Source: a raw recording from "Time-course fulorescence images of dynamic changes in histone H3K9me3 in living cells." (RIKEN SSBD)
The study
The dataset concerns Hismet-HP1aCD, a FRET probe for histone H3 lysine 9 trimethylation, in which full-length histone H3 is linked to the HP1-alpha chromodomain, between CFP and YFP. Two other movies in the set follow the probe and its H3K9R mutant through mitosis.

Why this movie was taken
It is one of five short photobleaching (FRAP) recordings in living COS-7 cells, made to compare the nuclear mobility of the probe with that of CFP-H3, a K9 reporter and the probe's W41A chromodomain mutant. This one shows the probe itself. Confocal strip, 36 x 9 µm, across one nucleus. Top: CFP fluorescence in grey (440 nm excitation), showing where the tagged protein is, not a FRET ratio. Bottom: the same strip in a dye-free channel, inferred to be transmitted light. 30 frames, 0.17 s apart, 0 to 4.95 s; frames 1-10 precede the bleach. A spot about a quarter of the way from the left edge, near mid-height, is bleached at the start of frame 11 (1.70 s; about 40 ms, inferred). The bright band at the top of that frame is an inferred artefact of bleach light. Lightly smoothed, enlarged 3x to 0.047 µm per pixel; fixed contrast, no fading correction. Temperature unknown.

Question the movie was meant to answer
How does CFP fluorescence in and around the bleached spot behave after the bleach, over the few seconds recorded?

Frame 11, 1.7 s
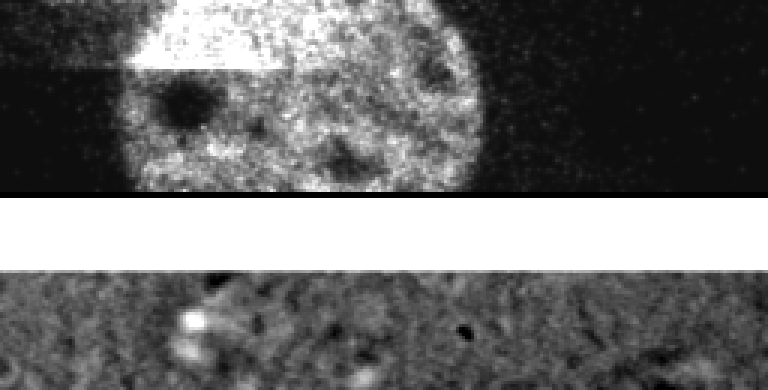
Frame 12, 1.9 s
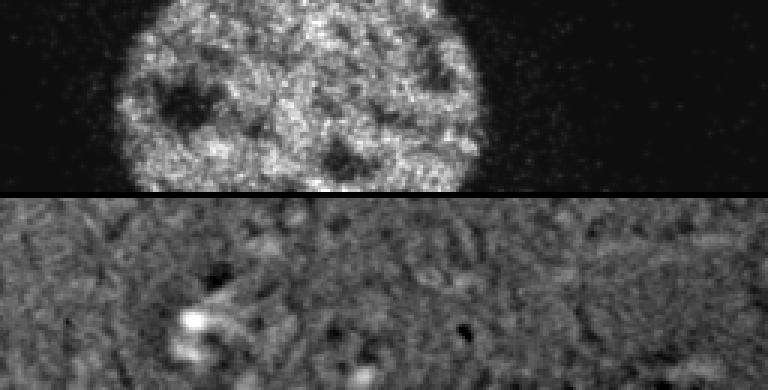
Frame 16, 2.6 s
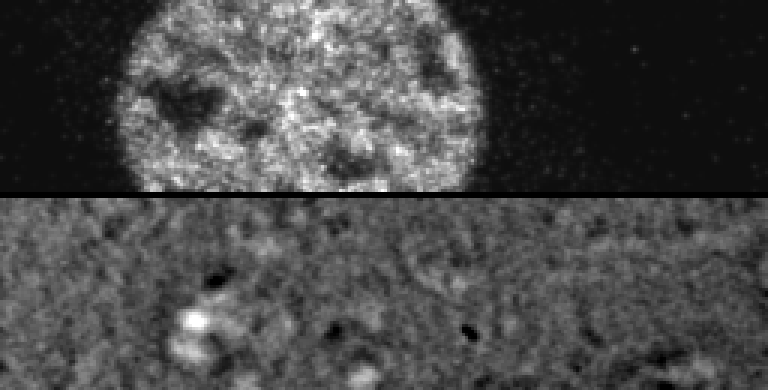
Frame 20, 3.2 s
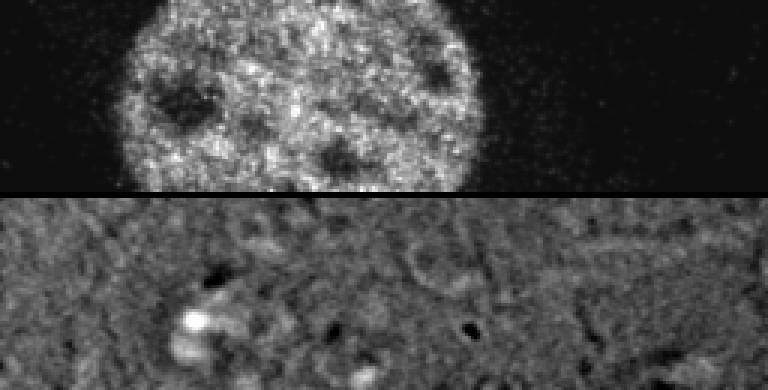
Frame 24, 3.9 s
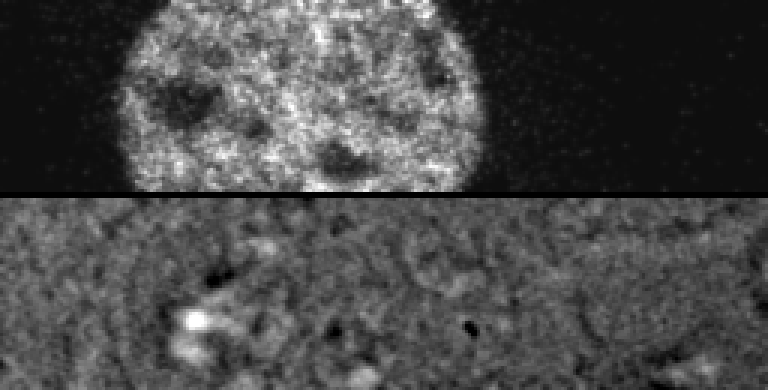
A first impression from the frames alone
A minority of the probe refills the hole while most stays in place, unlike CFP-H3. Earlier measurements put the spot at about 4% of its starting level at the bleach, 10% one frame later, about 17% by 1.5 s after it and 18-19% at the end. The companion CFP-H3 hole ends at 5-6% and the K9 reporter at about 95%. The frames show a hole that lightens slightly but keeps its place. Inference: most probe is held like a nucleosomal histone, but roughly 15% is mobile. That pool would carry a FRET state unrelated to local chromatin methylation and so dilute the sensor's signal. It could be unincorporated probe, excess from overexpression, or cleaved CFP-containing fragments. YFP or CFP photophysics is not excluded, and each construct was followed in one nucleus.

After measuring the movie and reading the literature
Part of the sensor's signal refills the hole
In the one nucleus filmed, about one seventh of this histone-based sensor's light returns within about two seconds of bleaching a spot while the rest stays dark, which suggests that some sensor is not locked into chromatin, although a reversible flicker of the fluorescent tag could give a signal of the same size.

The tests that would settle the cause could not be run: a bleach in fixed cells, many nuclei per construct, and a FRET ratio of the mobile pool. Each construct is one nucleus and one bleach.

What is seen. After the bleach the probe's CFP signal in the spot falls to about 2.5% of its start, reaches 9% within half a second and levels off near 17% by about two seconds, while the hole keeps its place and size. This happens in 1 of 1 probe nuclei. CFP-H3 (1 of 1) creeps from 0.2% to 4% with no fast phase; the K9 reporter (1 of 1) returns to about 93%. The first reader's observation holds.

What is inferred. The probe's curve equals the CFP-H3 curve plus about 14% of the K9 curve; a diffusion fit gives about 20%, against 4% for CFP-H3. I favour a diffusible minority of unincorporated probe, about 65%. Refill is about half as fast as for the K9 reporter, which argues against small CFP fragments as the main pool. A faint haze around the probe nucleus, missing in the CFP-H3 cell, would fit unassembled protein or autofluorescence.

The serious rival is reversible darkening of the tag. A published H2B-GFP spot bleach gave a 15.8% fast return that nearly vanished with a dye that does not photoswitch (PMC4169462), the same size as here. Two measurements favour this rival: the probe nucleus fades slightly before the bleach while CFP-H3 does not, and the probe regains a nearly constant 15-18% of its deficit in every zone. Three go against it. Zones of the CFP-H3 hole bleached no more deeply than the probe's regain at most 6% of their deficit, so a stronger CFP-H3 bleach is not the simple answer. A uniform local reversal reaches the observed fit difference in 1 of 150 simulations, diffusion in 61% (idealised noise). The refill is slower than published GFP switching. A depth-dependent reversal was not modelled, and CFP variant and laser settings are unknown.

Processing. Light smoothing (0.1 µm) and threefold enlargement cannot fill a hole over time. The display floor may under-read the darkest pixels, but zones starting at 16% or 37% also gain 15 and 11 points. One optical section cannot exclude refill from above and below; that too is mobility.

Nearest known work also reports apparent free pools of 21-25% for tagged H3 (PMC12724232), so a fast minority is ordinary. The source's Fig. 4B very probably plots this curve (inference from the file name; record). That the pool dilutes the sensor is untested.

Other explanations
1. Reversible dark state of the tag, about 25%. For: H2B-GFP spot FRAP shows an artefactual fast part of 15.8 ± 2.4% against 1.6 ± 1.2% with Halo-TMR, and the artefact grows as the bleach weakens (PMC4169462). Probe nucleus fades before the bleach (-1.5 ± 0.5 %/s, then -0.2 %/s); CFP-H3 does not (+0.3 ± 0.6); a biphasic fit gives 2.9 ± 3.1%, not significant. CFP-H3 hole darker and larger (0.002, about 8.2 µm², against 0.025, about 6.2 µm²). Constant gain/deficit in the probe. Against: CFP-H3 gains at most 6% of its deficit in any zone, including weakly bleached ones, if CFP variant and light were the same (unknown); tau 0.6-0.7 s is slower than the tabulated GFP rates of 3-12 per s that appear to be the reversion rates; uniform local reversal reaches the observed fit difference in 1 of 150 simulations. A reversal fraction that varies with bleach depth was not modelled.
2. YFP photophysics, about 5%. Recovering YFP should restore quenching and lower CFP, the wrong sign (established FRET logic). Leak of YFP light into the CFP channel is not excluded.
3. Small CFP fragments as the main mobile species, about 10% (sub-case of the diffusible pool). They should move faster than the K9 reporter; the refill is slower (0.68 against 0.30 s). A minor share is possible.
4. Rapid nucleosomal exchange, under 5%: plateau by about 2 s with most signal missing.
5. Drift, focus, normalisation, bleach light, display floor: about 2%.

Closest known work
Nearest: PMC4169462 (opened): H2B-GFP spot FRAP, apparent fast part 15.8%, true free fraction about 1%. Same: spot bleach, fast minority, immobile remainder, same amplitude. Differs: GFP, H2B; concluded to be an artefact.
PMC12724232 (opened): GFP-H3.1 'free pool', read as the first post-bleach value, 25.1 ± 1.2% and H3.3 21.4 ± 1.1% in uninfected cells; H2B and H4 free pools did not correlate with expression. Same: a minority of tagged H3 taken as free, similar size. Differs: no FRET probe; the measure includes incomplete bleach and dark states.
PMC4714512 (opened): GFP-H3.3 and H3.5 recover slowly after half-nucleus bleach; no fast pool analysed.
PMC3049323 (opened): H4-, H2B- and macroH2A-eGFP recover over hours.
PMC6629662 (opened by keyword): intrabody FRET probe for histone acetylation; no match for FRAP or incorporation.
Kimura and Cook was not found, and the id tried from memory was not in the open collection.
Left as new: only that a chromodomain-H3 FRET fusion shows a larger fast part than CFP-H3, in one nucleus each, and probably already plotted by the source.

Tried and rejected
Parametric bleach profiles fitted poorly in probe and CFP-H3 (chi2 460-706 for 196 points) and were replaced by free radial profiles. The integrated deficit (R<5 µm from 10.5 to 8.9 µm² in the probe, 11.2 to 10.8 in CFP-H3) cannot tell outflow beyond 5 µm from local reversal. Darkening 3-4 µm from the centre (0.976 at frame 11, about 0.92 later) would favour outflow but rests on one frame and is far larger than the diffusion model predicts; not used as separate evidence, though those zones enter the fits. Zone-wise gain/deficit did not show the fall towards the rim that I expected from diffusion. Biphasic fade not significant. One guessed file name refused.

